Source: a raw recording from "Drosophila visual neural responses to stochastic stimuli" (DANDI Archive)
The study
The authors changed ion channel expression in single cell types of the fly's motion-detection circuit and imaged direction-selective T4 (light edges) and T5 (dark edges) neurons, to ask how the timing of their excitatory and inhibitory inputs bears on speed tuning.

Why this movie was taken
It is one recording of many, not chosen for what it shows. By its label (T4T5_GC6f_CT1) it is a genetic control: CT1 driver (CT1 is an amacrine cell that inhibits T4), no manipulation. A living female's optic lobe was imaged by two-photon microscopy (930 nm); T4 and T5 express GCaMP6f, brighter as calcium rises. Left: fluorescence, fixed contrast. Right: dF/F against each pixel's 25th percentile in the clip, black -99.7%, white +435.5%. The session used visual stimuli, but what was shown and when is not stored. The clip covers 0-59.69 s (195 frames, each averaging 4 raw frames, about 0.31 s; 13 Hz assumed, though the series header says 3 Hz), the start of a longer recording. Scale unknown. Frames appear already motion-corrected; 21 strongly shifted raw frames were moved back, so black margins, bright edges and jumps can be artefacts. Stripes or uniform flicker are probably stray stimulus light. Bleaching is uncorrected.

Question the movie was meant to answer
Do T4/T5 calcium signals change during this minute in a control fly, and if so where and when?

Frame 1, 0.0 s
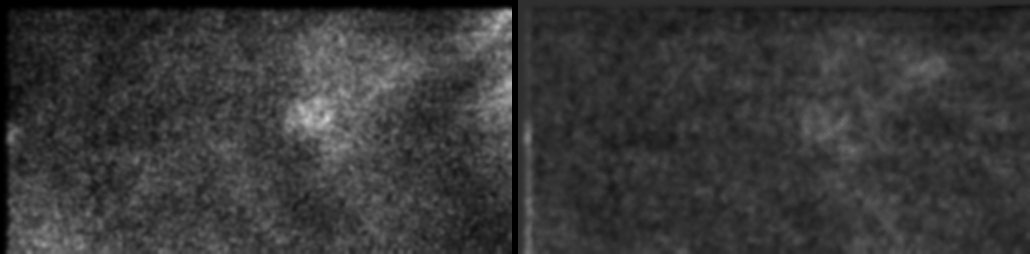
T4 and T5 neurons are the fly's first direction-selective cells, T4 for moving light edges and T5 for moving dark edges. From other work, T4 dendrites lie in the innermost medulla and T5 dendrites in the outer lobula, where each compares excitatory and inhibitory inputs from neighbouring points in visual space. Motion in the preferred direction depolarizes the cell, calcium enters, and its axon signals in one of four lobula plate layers, each tuned to one direction. CT1, a single giant amacrine cell per side, supplies GABAergic inhibition locally, column by column. The study alters ion channels in such inputs to ask whether their timing sets speed tuning. Here CT1 carries only the driver, so its inhibition should be intact.

At the start, most T4/T5 processes are at low calcium: GCaMP6f is dim and grainy across the neuropil, with dF/F near baseline. One compact cluster of processes is brighter, and it and a second patch nearby sit modestly above their own baseline, so some cells are probably mildly active already. The tissue at the far edge is bright with little matching dF/F, which fits dense expression or high resting calcium better than a response. Individual neurites and the lobula plate layers cannot be identified, nor can T4 be told from T5.

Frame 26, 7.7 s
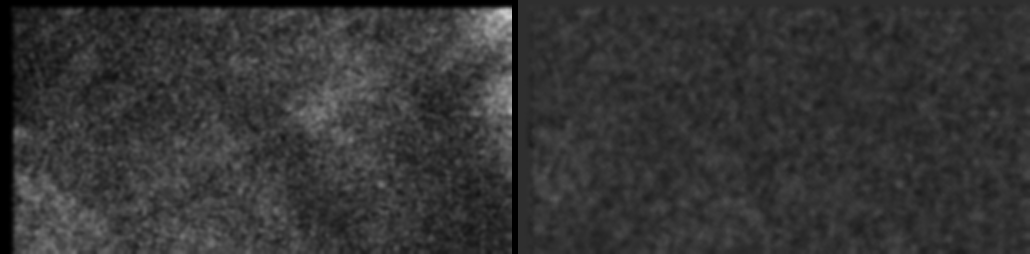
The mildly active T4/T5 processes return to rest, and the population then stays quiet. The bright cluster and its neighbouring patch lose most of their extra GCaMP6f signal by 1.2 s and fall to baseline dF/F, with no renewed rise up to 7.7 s. Probably their excitatory drive ended, so calcium channels closed while pumps and exchangers cleared the calcium. GCaMP6f unbinds calcium within a fraction of a second to about a second in other neurons, so the speed fits. A focus shift or early bleaching at the start of recording could also contribute to a single drop like this.

The cluster stays faintly visible at baseline, so part of its brightness reflects dense processes or indicator rather than activity. The far-edge tissue also stays bright without a dF/F rise, supporting the earlier reading. The slight brightening in the opposite lower corner is too weak to call a response. This quiet fits cells receiving little effective motion input, but the stimulus is unknown.

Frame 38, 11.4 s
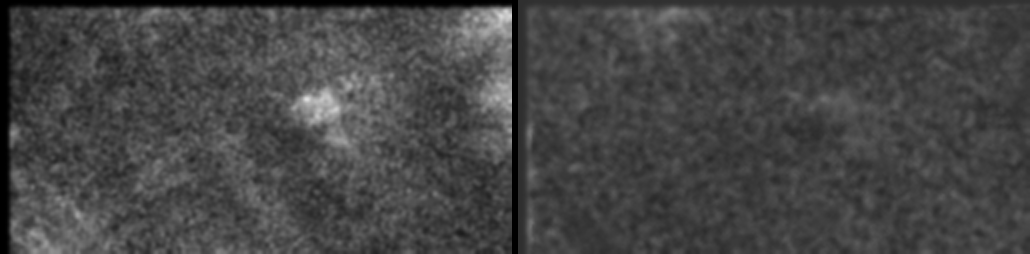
The same cluster of T4/T5 processes and its neighbouring patch become active again and stay active, probably through sustained or repeated excitation of a few cells with nearby receptive fields. Their GCaMP6f signal climbs above the surrounding neuropil from 8.0 s, is mostly up by 8.6 s and peaks near 10.5 s at roughly 0.8 dF/F. About two-thirds of that excess remains at 11.4 s. GCaMP6f would fade within about a second of a brief input, so calcium is probably being renewed. The cluster keeps its place to within small jitter, so a sideways shift cannot explain the rise, though small focus changes may alter its sharpness.

The whole field also brightens slowly and evenly from about 7.4 s, reaching some 40% above its earlier level by 11.4 s. A rise that ignores the pattern of labelled processes is probably stray light from a brightening stimulus screen, not calcium. The cluster's response starts within a second of that change, which suggests a visual trigger. The dark zone beside the cluster shows no such gain, so the activity is local.

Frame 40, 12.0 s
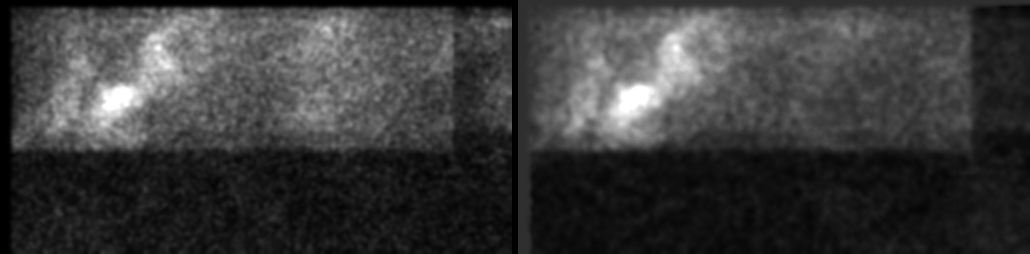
A wave of T4/T5 activity enters the field, probably as a light edge sweeps across the cells' receptive fields. GCaMP6f brightens at one margin at 11.7 s, and by 12.0 s a brighter body with a connected arm lies further in, with dF/F near 5 at its peak. Neighbouring columns view neighbouring points in space, so a moving edge should recruit T4/T5 cells in order and carry a bright front through fixed tissue. Stray screen light is still rising, which points to a light edge and so to T4 cells, which respond to brightness increments (PMC5582866). Four other control flies of this dataset also show local activity about 12-13 s into their recordings, as a shared stimulus would produce and chance movement would not.

The patch around the original cluster stays near its earlier place and its signal is still raised, though blurred, so the brain has not moved far. The dark, straight-edged area is missing data, not inhibition by CT1. The stored alignment probably jumped by following the bright front, and restoring those frames lost part of the field.

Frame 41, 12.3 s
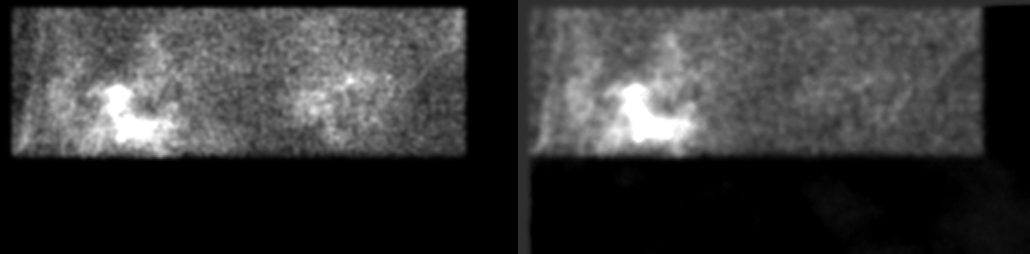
The wave of T4/T5 activity moves deeper into the field. The bright body becomes a larger, saturated, bent mass ahead of its earlier position, while the arm behind it fades as the cells recruited first lose their drive. Fine strands light up at both ends of the remaining field, probably single neurites or small bundles with raised calcium. GCaMP6f rises within about 0.3 s, so a front of newly excited cells can change the outline this fast.

The tissue itself is close to its usual place: the original T4/T5 cluster is sharp and lies where it did before the wave. This fits sequential calcium entry better than a large brain displacement, although small shifts or a depth change may contribute. The cluster is above its own rest level too, but far less than the front. The fully black area has no data, probably because of the alignment jump, so neurons there may be active without being seen.

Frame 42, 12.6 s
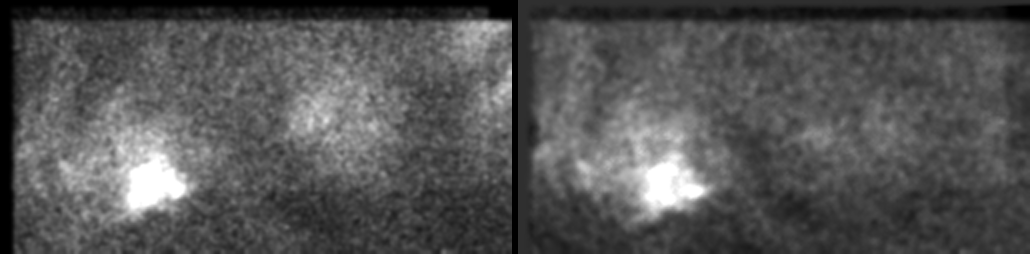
The front of T4/T5 activity keeps travelling away from the margin where it entered. In about 0.9 s it has crossed roughly 60% of the imaged depth and become a compact, saturated body at about 3.5 dF/F, while the upper limb of the bent mass has faded. That order, with new processes brightening ahead and earlier ones dimming behind, suits neighbouring cells being excited in turn by a moving light edge.

Neuropil without data at 12.3 s is visible again, and the far-edge tissue and original cluster are at their usual places. The distance between the front and the cluster has therefore changed because the activity moved, not because the brain deformed. The cluster is diffuse but still above its surroundings. The rest of the neuropil is evenly brighter than before, mostly from stray screen light, so only the front and cluster stand out as local responses.

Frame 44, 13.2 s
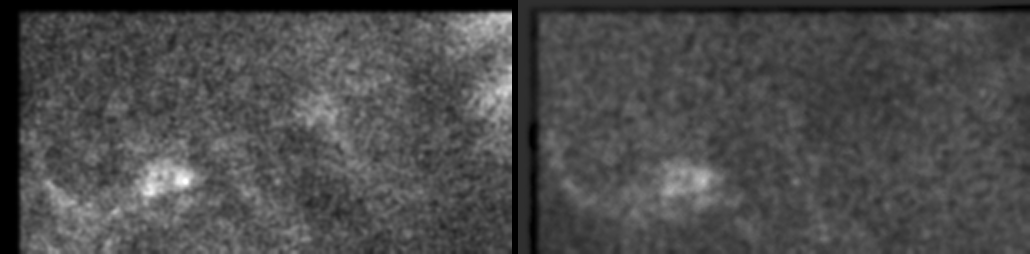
The last T4/T5 processes reached by the wave lose their excitation, and calcium clears. The bright body stays almost in place while its signal drops by about half between 12.9 and 13.2 s, which suits calcium channels closing, pumps and exchangers removing calcium, and GCaMP6f releasing it. It shrinks from a saturated mass to a two-lobed remnant, and the curved strands near the margin dim and change in detail as activity in single neurites ends. Small movements may add to those changes, but the visible landmarks hold their places.

The original cluster, raised since about 8 s, falls back to rest by 13.2 s, so its excitation ends at about the same time as the wave. The even brightness of the field does not fall with these responses: it stays more than half above its level before 7 s. Light from the screen, not calcium, probably keeps it up. The far-edge tissue is bright without a clear response.

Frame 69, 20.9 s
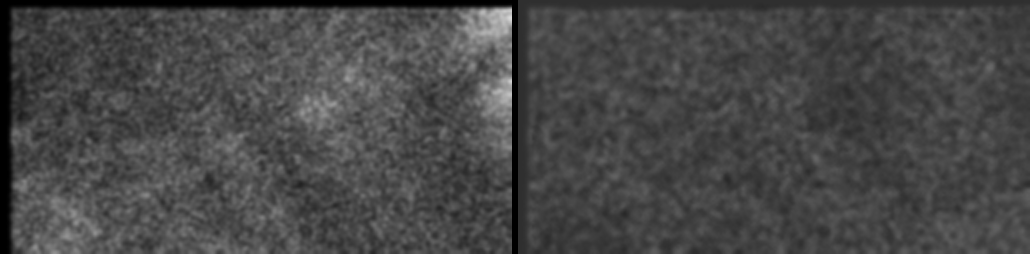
The visible T4/T5 processes rest while the screen probably stays bright. The last trace of the bright body fades in place and is gone by about 14.2 s, as expected when calcium clears after the wave, and no local rise follows through 20.9 s. The original cluster stays faint at rest level, and the far-edge tissue is bright without changing, as expected for dense expression or high resting calcium.

The neuropil as a whole remains about 50% brighter than before 7 s, in an almost flat plateau that starts to dip at about 20.6 s. The extra light is the same in dim and bright tissue, so it is added stray light and not GCaMP6f reporting calcium, which would scale with labelled processes. If the screen is indeed steadily bright, the quiet fits cells that respond to moving edges rather than to constant light. The side margin narrows slowly, so some drift of the tissue or its alignment continues, but it is too small to affect this reading. How much CT1 inhibits these cells at rest cannot be seen.

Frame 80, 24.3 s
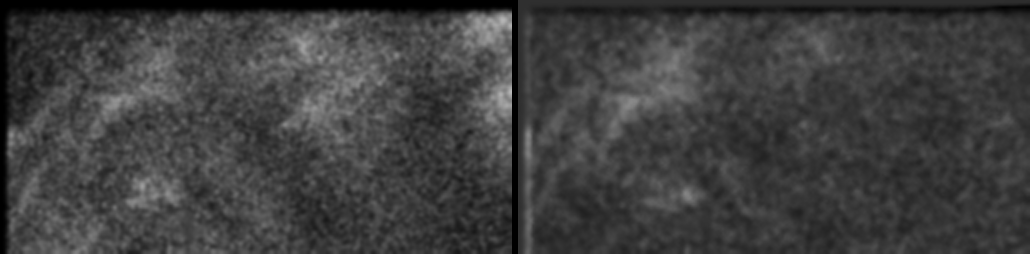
A second wave of T4/T5 activity is starting at the side where the first one entered, probably as a dark edge begins to cross the cells' receptive fields. The even stray light falls steadily from about 21 s, then a thin curved strand brightens near the margin at 23.7 s. It widens into a band by 24.0 s, and by 24.3 s the band lies further inward, with a small patch appearing deeper in the field. This ordered advance suits neighbouring cells being recruited in turn. A falling screen would drive T5, which responds to brightness decrements (PMC5582866), more than T4.

The original cluster and far-edge tissue hold their places, so the front is moving through nearly still tissue. The signal is modest so far, and small shifts at the margins may sharpen or blur single strands. The cluster shows no clear gain, so the early response is confined to one part of the field.

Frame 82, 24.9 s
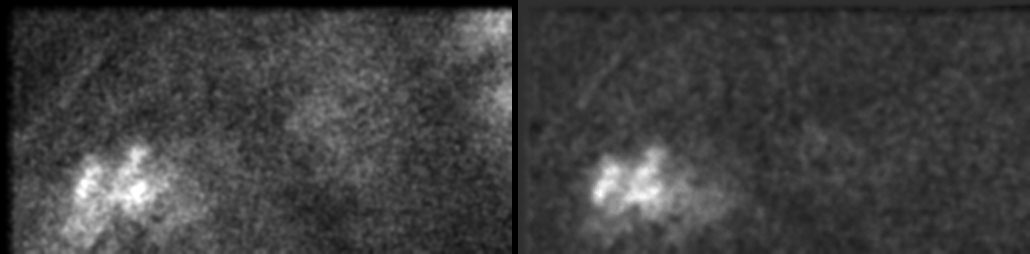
The second wave reaches its strongest point: a local group of T4/T5 processes fills with calcium within about 0.6 s. Several compact knots brighten at 24.6 s, and by 24.9 s they have merged into a two-lobed cluster at roughly 3 dF/F, while the band nearer the margin has gone dark behind them. Three of the knots keep roughly their positions, as neurites filling with calcium should. Neighbouring cells are probably sharing excitation that outweighs their inhibition as the edge passes.

The activity has travelled the same way as the first wave and ends in much of the same tissue, so edges of both signs moving in one direction may be exciting cells with a shared preferred direction. The far-edge tissue and original cluster stay at rest and in place. Four other control flies of this dataset also become locally active about 23-25 s into their recordings, which supports a shared visual stimulus over movement of this fly's brain.

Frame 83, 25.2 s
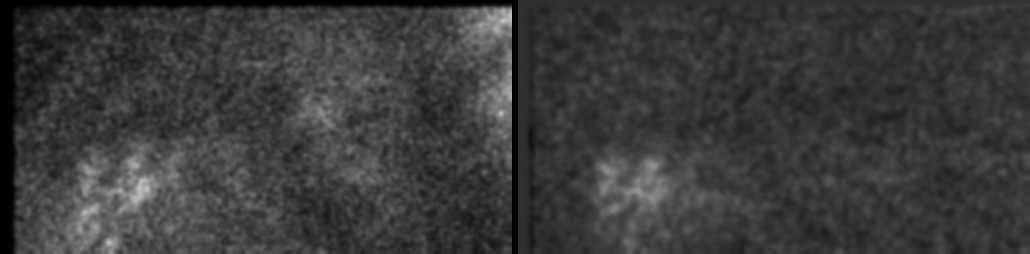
The excited group of T4/T5 processes loses about half of its GCaMP6f signal within one frame, as calcium clears after the edge has probably passed. The two lobes keep roughly their places while dF/F falls from high to modest, leaving a mesh of thin strands where the knots had merged. The excitatory drive has probably ended, calcium channels have closed, and pumps and exchangers are removing the calcium. The pace, a halving in about 0.3 s, matches the fading of the first wave and suits GCaMP6f after a brief input.

The original cluster and far-edge tissue keep their places at rest level, so this is neither a shift of the brain nor a spread of activity through the visible population. The mesh probably shows individual neurites that were too saturated or blurred to separate at the peak.

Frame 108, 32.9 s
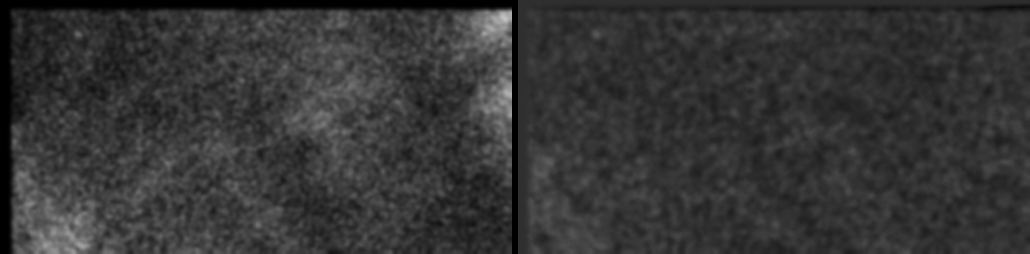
The T4/T5 processes excited by the second wave finish returning to rest, and the population is then mostly quiet while the screen is probably dark. The mesh fades through 25.5 s and is at baseline by 25.8 to 26.5 s, as expected for calcium clearance. Stray light also reaches its low level by about 26 s and stays flat. The lack of a dim outline afterwards means only that these neurites are faint at rest.

One separate patch of neuropil, between the original cluster and the near edge of the field, brightens abruptly at 28.3 s and decays in place by about 29.2 s. Its fixed position and GCaMP6f-like decay make brief calcium entry into a few cells likely. It comes with only a slight change in background light, so its trigger is unknown.

From 32.6 s, tissue in the corner at the side margin brightens and is stronger by 32.9 s, just as the stray light starts to rise. This is probably local calcium entry, though the margin shifts slightly. The cluster and far-edge tissue stay at rest.

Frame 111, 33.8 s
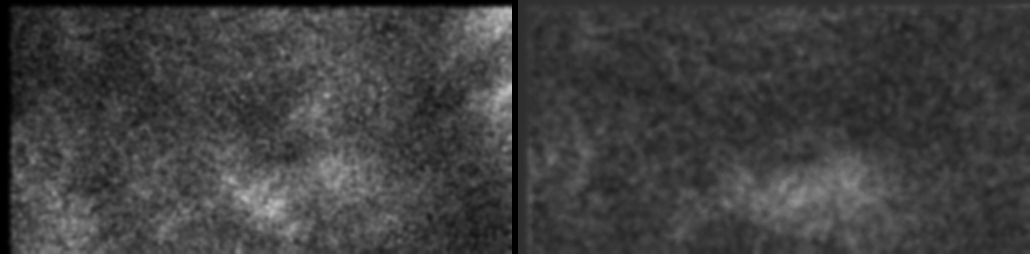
A third wave of T4/T5 activity begins, this time from the near edge of the field opposite the margin where the first two entered. GCaMP6f rises faintly at that edge at 33.2 s, strengthens into two patches by 33.5 s and forms a wider band further inward by 33.8 s. This order over about 0.6 s suits retinotopically neighbouring cells being recruited one after another. Stray light is rising again, so a light edge is probably sweeping past, which would excite T4, but in the opposite direction to the first wave. The timing supports this: the first wave appeared about four seconds into its light rise, whereas this one follows within about a second, as expected if the edge starts from the other side of the screen.

The original cluster and far-edge tissue hold their places, so the front moves and the brain does not. The cluster sharpens briefly at 33.2 s but shows no lasting gain. The corner activity of 32.9 s weakens as the band grows.

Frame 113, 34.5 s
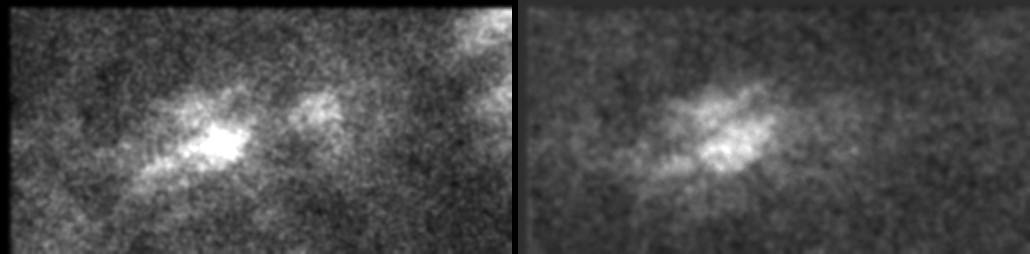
The third wave strengthens as it advances: a compact group of T4/T5 processes deeper in the neuropil fills with calcium. Its core appears by 34.2 s beyond the earlier band and is larger and saturated by 34.5 s, at about 3 dF/F, while the band behind it fades. A front that brightens new processes ahead and leaves earlier ones dimming is what a moving edge should produce. Excitation of these cells probably outweighs their inhibition for only a few tenths of a second each.

The original cluster now responds too, rising clearly above the surrounding neuropil at 34.5 s after being at rest at 34.2 s. It keeps its place, as does the far-edge tissue, so calcium entry is more likely than a shift, though focus may add to its sharpness. Wedges and side strands come and go as individual neurites join and leave the response. The four other control flies are also strongly active about 34-35 s into their recordings.

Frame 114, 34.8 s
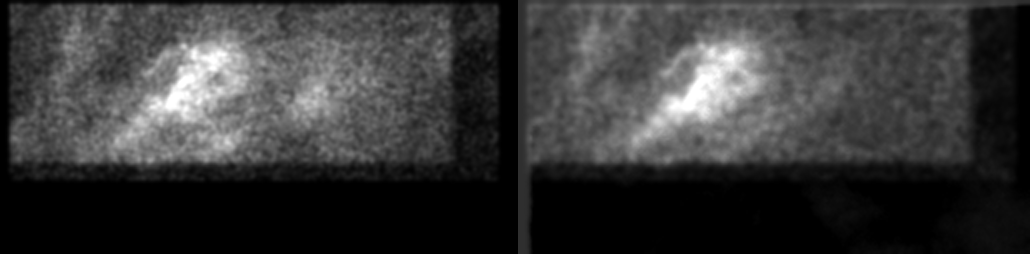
The third wave of T4/T5 activity moves on, and the tissue excited at 34.5 s is already dimming. The front is now a long oblique streak with a fine looped strand beside it, further along the same course. Fixed neurites keep their layout, but different neurites are taking over the response, so the bright shape changes while the tissue stays still. The original cluster lies close to its usual place and remains above rest, though weaker than at 34.5 s, which suits decaying calcium.

Part of the field, including the far-edge tissue, is missing, and activity there is unknown. Data are lost only when the response is strongest, as in the first wave, so the stored alignment probably followed the bright front. A small real movement cannot be excluded, but a large lurch is not needed and would have displaced the cluster.

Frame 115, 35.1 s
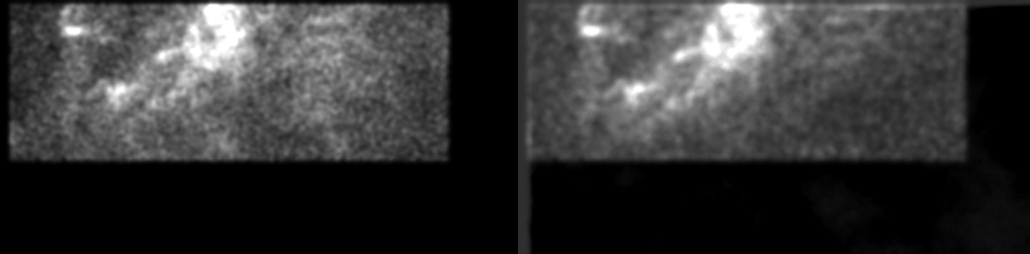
The front of the third wave has nearly reached the margin where the first two waves entered. The streak of 34.8 s dims within one frame, while a saturated, lobed mass at about 4 dF/F lights up further along, cut off by the field edge. Separate bright knots also stand out toward the side margin, probably neurites of other cells that the edge is exciting at the same moment. The change of layout follows the course the wave has held since 33.2 s, so sequential calcium entry explains it better than tissue sliding through the plane.

The knots and thin links are sharp here because the averaged raw frames share a similar alignment. The original cluster has returned to rest after its brief response, and its outline is hard to make out, so a small focus change or weak match of the frames may also be present. Nothing shows inhibition by CT1. The missing-data zones hide the far-edge tissue and half of the depth the wave has already crossed.

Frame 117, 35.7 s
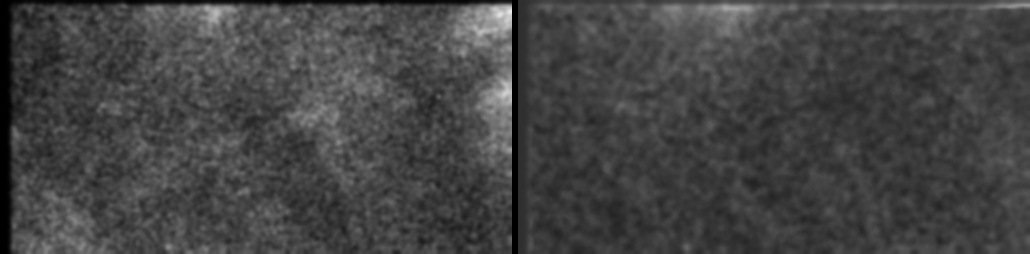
The third wave leaves the field at the margin where the first two came in, and the processes behind it clear their calcium. By 35.4 s only a wedge at that edge is still bright, and by 35.7 s a weak dF/F glow remains there. The separate knots fade at the same time, one of them almost in place, as expected when GCaMP6f releases calcium. From first patch to exit, the activity takes about two to two and a half seconds to cross the imaged depth.

The missing-data margins disappear by 35.7 s, when the saturated signal that probably misled the alignment has gone. The original T4/T5 cluster is visible at its usual place and at rest, and the far-edge tissue is bright again without a clear dF/F rise. The even background remains raised, so the screen is probably still bright or brightening while these cells fall quiet.

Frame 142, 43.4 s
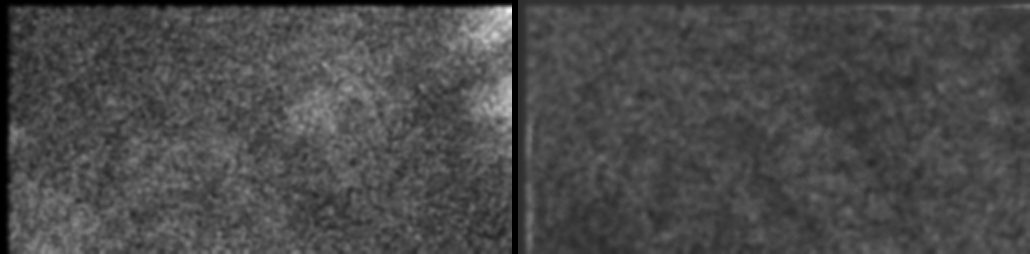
The visible T4/T5 population is at rest for the seven seconds after the third wave, with no local calcium response. The last glow at the field edge is gone by about 36.3 s, and the original cluster keeps its place at its resting level, so small changes in its sharpness probably reflect focus and noise.

The whole neuropil meanwhile brightens evenly until about 38.5 s and then holds a flat plateau, about 50% above its level before 32 s and close to that of the earlier plateau near 15-20 s. Stray light from a screen that fills with light and then stays bright explains this better than calcium, because the cells responded only while the front was passing. The quiet under steady light again fits neurons driven by moving edges.

One small spot at the side margin varies in brightness with the width of the blank margin there, so it is probably bright tissue moving slightly in and out of view. CT1's inhibition at rest cannot be judged.

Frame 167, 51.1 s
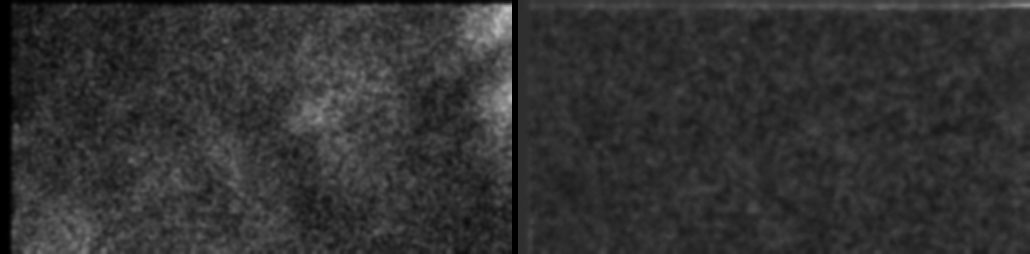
A fourth, weaker wave of T4/T5 activity crosses the neuropil from 46.2 to 47.4 s, in the same direction as the third. A small knot near the side margin and a faint arch brighten first. By 46.5 s a broader patch is active, at 46.8 s an oblique streak lies further along at about 2 dF/F, and by 47.1 to 47.4 s weaker activity approaches the margin where the third wave left. The original cluster responds briefly at 46.8 s. It and the far-edge tissue hold their places, so cells are being recruited in turn within nearly still tissue. The four other control flies are also active about 45-47 s into their recordings.

Stray light starts to fall at about the same time and drops evenly from 47 to 50 s, so a dark edge is probably sweeping past and T5 cells are the likeliest responders. The low, even background afterwards reflects a darker screen, not cells losing calcium or inhibition by CT1. The neuropil is otherwise at rest through 51.1 s.

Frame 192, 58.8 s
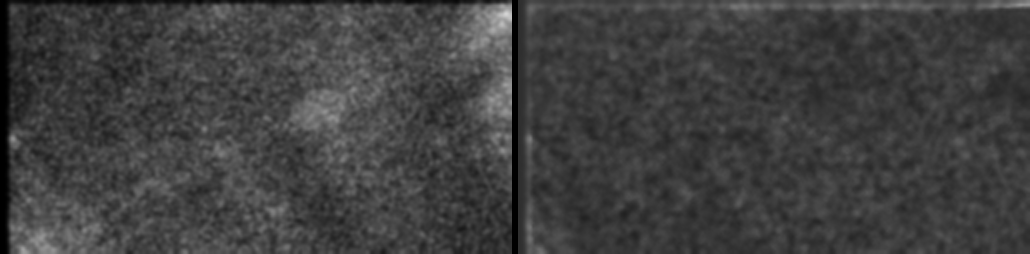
The T4/T5 neurons are quiet at first and then show small local responses, with no wave crossing the field. The background stays low and flat until 56.0 s, apart from weak brightening in the corner at the side margin from 52.3 to 53.5 s. That corner brightens again from 56.3 to 57.2 s, as the even stray light starts to rise. Both could be brief calcium entry, but the margin shifts in this period and sharp strands come and go, so movement may contribute.

The clearer event is in the original cluster. It rises from 57.8 s, peaks at 58.2 s at about 0.7 dF/F with a thin strand trailing from it, and has lost most of this by 58.8 s. It keeps its place, so calcium entry is likely, though sharper focus helps to show it. The same cluster became active early in the light rise near 8 s, which suggests that these cells respond again to the start of a brightening stimulus, this time more briefly. The even rise of the whole field remains stray light.

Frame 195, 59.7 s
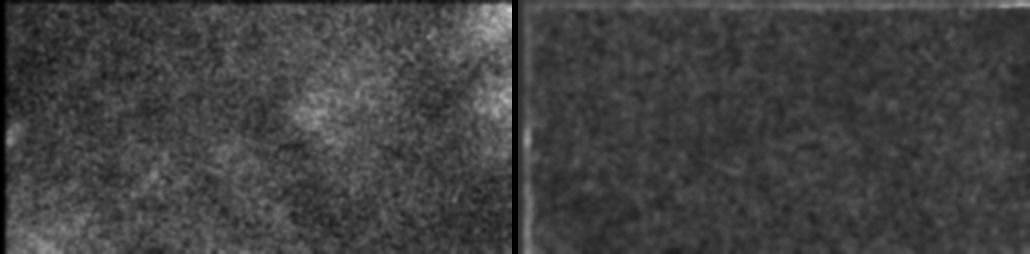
The visible T4/T5 neurons end the minute near rest, with no wave in view. A fine strand in the corner and the knot at the side margin brighten at 59.1 s and fade by 59.4 s. This could be brief calcium entry, but it is weak and small shifts of the margin could produce it. The original cluster keeps only a slight excess after its response at 58.2 s. The even stray light has risen since about 56 s and levels off here, so the screen has probably brightened again without yet driving a strong response in this part of the field.

Over the whole minute, the strongest signals are the travelling waves near 12, 24.5, 34.5 and 46.8 s, which coincide with rises and falls in stray light and with activity in other flies. They are therefore probably visual responses, not lurches of the brain. Since the exact stimulus is not stored, the record still cannot measure tuning or test CT1's inhibition.

